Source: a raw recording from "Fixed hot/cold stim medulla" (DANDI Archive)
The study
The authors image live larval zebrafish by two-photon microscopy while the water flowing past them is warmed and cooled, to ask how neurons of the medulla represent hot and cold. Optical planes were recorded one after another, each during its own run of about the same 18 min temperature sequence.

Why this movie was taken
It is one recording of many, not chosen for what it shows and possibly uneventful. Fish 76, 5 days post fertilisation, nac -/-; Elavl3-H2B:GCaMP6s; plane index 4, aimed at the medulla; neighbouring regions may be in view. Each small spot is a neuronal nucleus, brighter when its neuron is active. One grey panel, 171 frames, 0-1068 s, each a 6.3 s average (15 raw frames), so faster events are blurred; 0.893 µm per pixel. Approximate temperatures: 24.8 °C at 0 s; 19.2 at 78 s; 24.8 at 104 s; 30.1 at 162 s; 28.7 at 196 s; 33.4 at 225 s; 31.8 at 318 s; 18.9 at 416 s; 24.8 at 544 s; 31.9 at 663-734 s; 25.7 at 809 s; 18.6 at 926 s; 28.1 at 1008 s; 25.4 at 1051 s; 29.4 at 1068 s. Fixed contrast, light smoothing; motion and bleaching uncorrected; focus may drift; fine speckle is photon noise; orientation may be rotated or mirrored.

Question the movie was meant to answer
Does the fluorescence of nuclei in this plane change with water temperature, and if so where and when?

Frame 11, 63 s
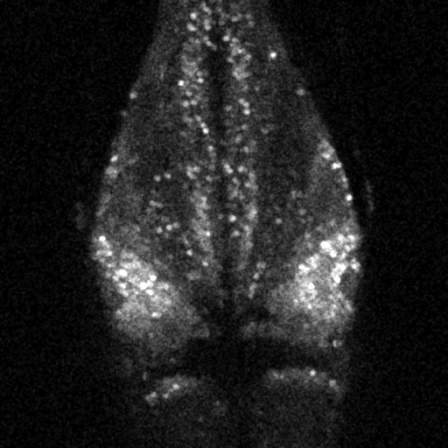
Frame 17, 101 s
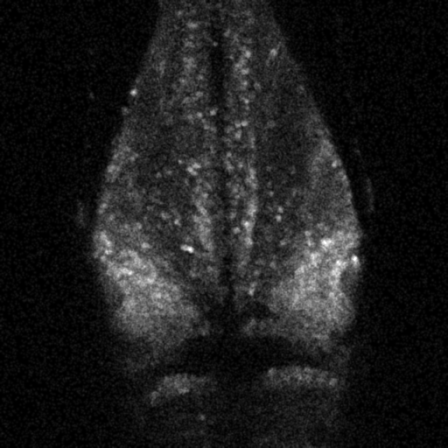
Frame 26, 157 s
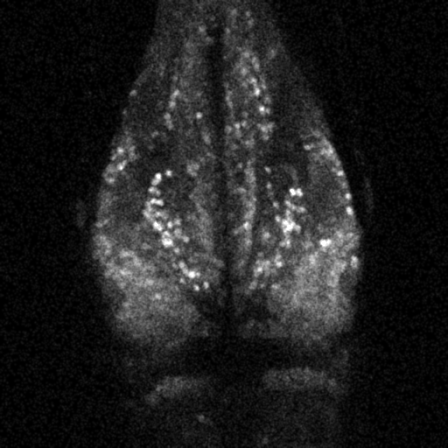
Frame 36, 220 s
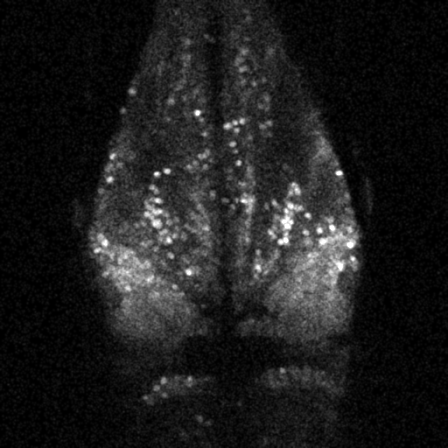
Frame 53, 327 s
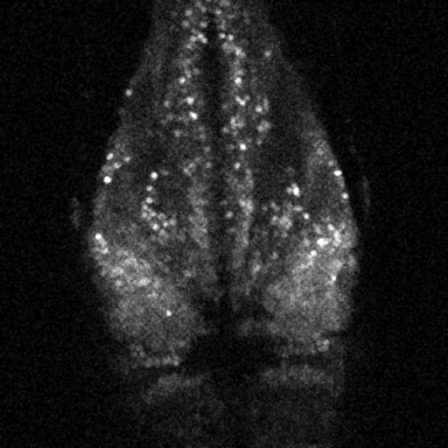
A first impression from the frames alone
Cold activity in the granule territories ends at a colder temperature than that at which it began. Seen: discrete nuclei fill the territories during cooling, hold through the 18.5 °C plateau to 496 s, then are mostly diffuse by 515 s, and again by 986 s, with water still about 19-21 °C. Established: slow nuclear calcium clearance should delay an apparent switch-off during warming, so lag cannot create this direction of hysteresis. Lag would produce some gap on cooling, but in the direction that hides the effect. Inference: warming actively suppresses the cells, cold receptors fall silent on rewarming, or a bistable network state is ended by the sign of dT/dt.

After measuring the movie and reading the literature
Cold-responsive hindbrain cells often switch off early on rewarming
In a larval zebrafish, many brain cells that light up as water cools go dark 15-20 seconds after it starts to rewarm, while it is still colder than when they lit up, but this early switch-off is clear in only some cooling episodes and fish.

The claim is true of some cooling episodes, not all. No temperature was measured at the fish, so the cause cannot be settled here. In two lateral hindbrain territories, 60 cold-responding nuclei were followed after registration. On dip 2 the nuclei went half-off at a colder temperature than half-on in 41 of 51 cases, and on dip 3 in 35 of 42; if frame times mean frame centres, 37 of 51 and 30 of 42. On the short first dip it is 34 of 52 or 20 of 52, so no reliable gap. The 6.3 s averaging and the piecewise-linear temperatures could therefore have produced the first-dip gap, but not those of dips 2 and 3, whose medians stay at 2.55 and 1.84 C. At 515 s the signal is 40% of peak, not yet gone.

Across four usable movies, by frame centre, 6 of 12 dips show the gap, 4 span zero and 2 are reversed. Fish 71 shows it in all three dips, fish 76 plane 1 only in the long dip, fish 85 in none reliably. Two other planes have tissue-wide waves and cannot be used. Midline medullary cold cells show a gap too, so it is not special to these territories.

Indicator lag has the wrong sign. Water at the fish leading the recorded value has the right sign, and hot cells that also switch off early do not argue against it. Yet dips 2 and 3 need different leads in all four movies. In the main movie the nuclei are suppressed after rewarming to 25 C and recover at nearly constant temperature, 54 of 60 nuclei, while background dims slightly. A level-plus-rate model fits better in all four movies and predicts held-out dips better in 8 of 9 tests in three of them, sometimes by little; fish 85's first dip favours lead and plane 1 is not predicted. Recovery is weak or confounded in the other movies. The larger gap after long heat, in 4 of 4 movies, suggests adaptation.

A rate-sensitive or adapting cold signal is therefore the best reading, about 65%. Receptor silence and central suppression are not separated. A bistable state is unlikely because onset is graded and intermediate levels persist. The nearest paper opened, PMC4591370, describes cold endings silenced by reheating and hysteresis in the response to cold. What remains new is a case in central neurons of larval fish; granule-cell identity is assumed. The source paper was not found.

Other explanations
1. Water at the fish leads the recorded value. Needed test, thermometry at the fish, cannot be run. For: it gives a gap of this sign; hot cells also switch off early (off hotter than on: main 29.8/30.6, fish 85 28.5/32.3, fish 71 27.2/30.5, plane 1 28.1/32.0 C), which lead, adaptation and rate coding all predict. Against: no one lead closes the gaps, needing -1, 10 and 5 s for dips 1-3 in the main movie, 2.5, 5.5, 0.5 in fish 85, 9.5, 21.5, 9.5 in fish 71, -7.5, 7.5, -1.5 in plane 1 (dip 1 has no plateau, so compare dips 2 and 3 first); a lead cannot make the main movie's recovery at steady 25 C; worse fit in 4 of 4 movies. Some lead of a few seconds remains possible (joint fits 0.2-5 s). As sole cause about 10%, and more for fish 85 alone.
2. Bistable state ended by the sign of dT/dt. Against: graded onset over about 27-19 C, intermediate level near 25 C, gradual recovery; single cells were not tested for steps. About 5%.
3. Local inhibition by warm-driven cells, a form of the best explanation. The bright hot cells in this plane start at about 28-30 C, too late; other inhibitory cells are untested. About 10%.
4. Focus, motion, averaging or timing. Timing moves each gap by 0.4-1.4 C and removes dip 1; it does not remove main dips 2 and 3. As the whole cause about 7%.
5. Indicator lag: wrong direction; fitted lag goes to zero.

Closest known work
Nearest opened: PMC4591370 (passages only). Mammalian cold nerve endings raise firing on cooling, fall silent on reheating, then recover; Fig 7 caption is 'Mechanism of hysteresis in the response to cold', attributed to slow TRPM8 desensitisation. Same: direction, silence, recovery. Differs: peripheral endings and a model. Left as new: seeing it in a population of central neurons of larval fish, in some dips only. PMC7272120 (passages only): warming suppresses ongoing cool-driven C-fibre firing in mouse; differs in species and level. PMC10368569 (keyword passages only): zebrafish cerebellum review; no thermal-response passage returned. PMC5701187 (not opened; abstract): zebrafish granule neurons show positive and negative changes, in visual behaviour. PMC4843090 (not opened; abstract): insect cold cells excited by cooling and inhibited by warming.

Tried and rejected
First registration call failed on a library argument. Tests the claim needs: (a) both timing conventions, run, and against the claim for dip 1 and fish 85; (b) unselected pixels, run: dip-2 gap present in 4 of 4 movies (24.6/20.9 main, 22.9/20.6 fish 85, 25.7/21.6 fish 71, 25.2/21.6 C plane 1), without error estimates; (c) fixed-lead test, run, no common lead; (d) thermometry at the fish, slow staircases and tail recording, cannot be run. Hot cells do not discriminate lead from adaptation.
Recovery at 25 C, measurements against: fish 85 27 of 48 nuclei (p=0.04); fish 71 33 of 49, but unselected mean does not rise (0.026 to 0.016); plane 1 27 of 40, but its mean falls (0.77 to 0.34) from a strong persistent patch; main midline cells do not rise in the window used (0.42 to 0.28), though they dip to -0.01 at 534 s and reach 0.60 at 553 s.
Plane 1 looks like a strong local cold patch, not a tissue-wide wave, and may be a different cell group. Planes 5 and 8 rejected for waves.

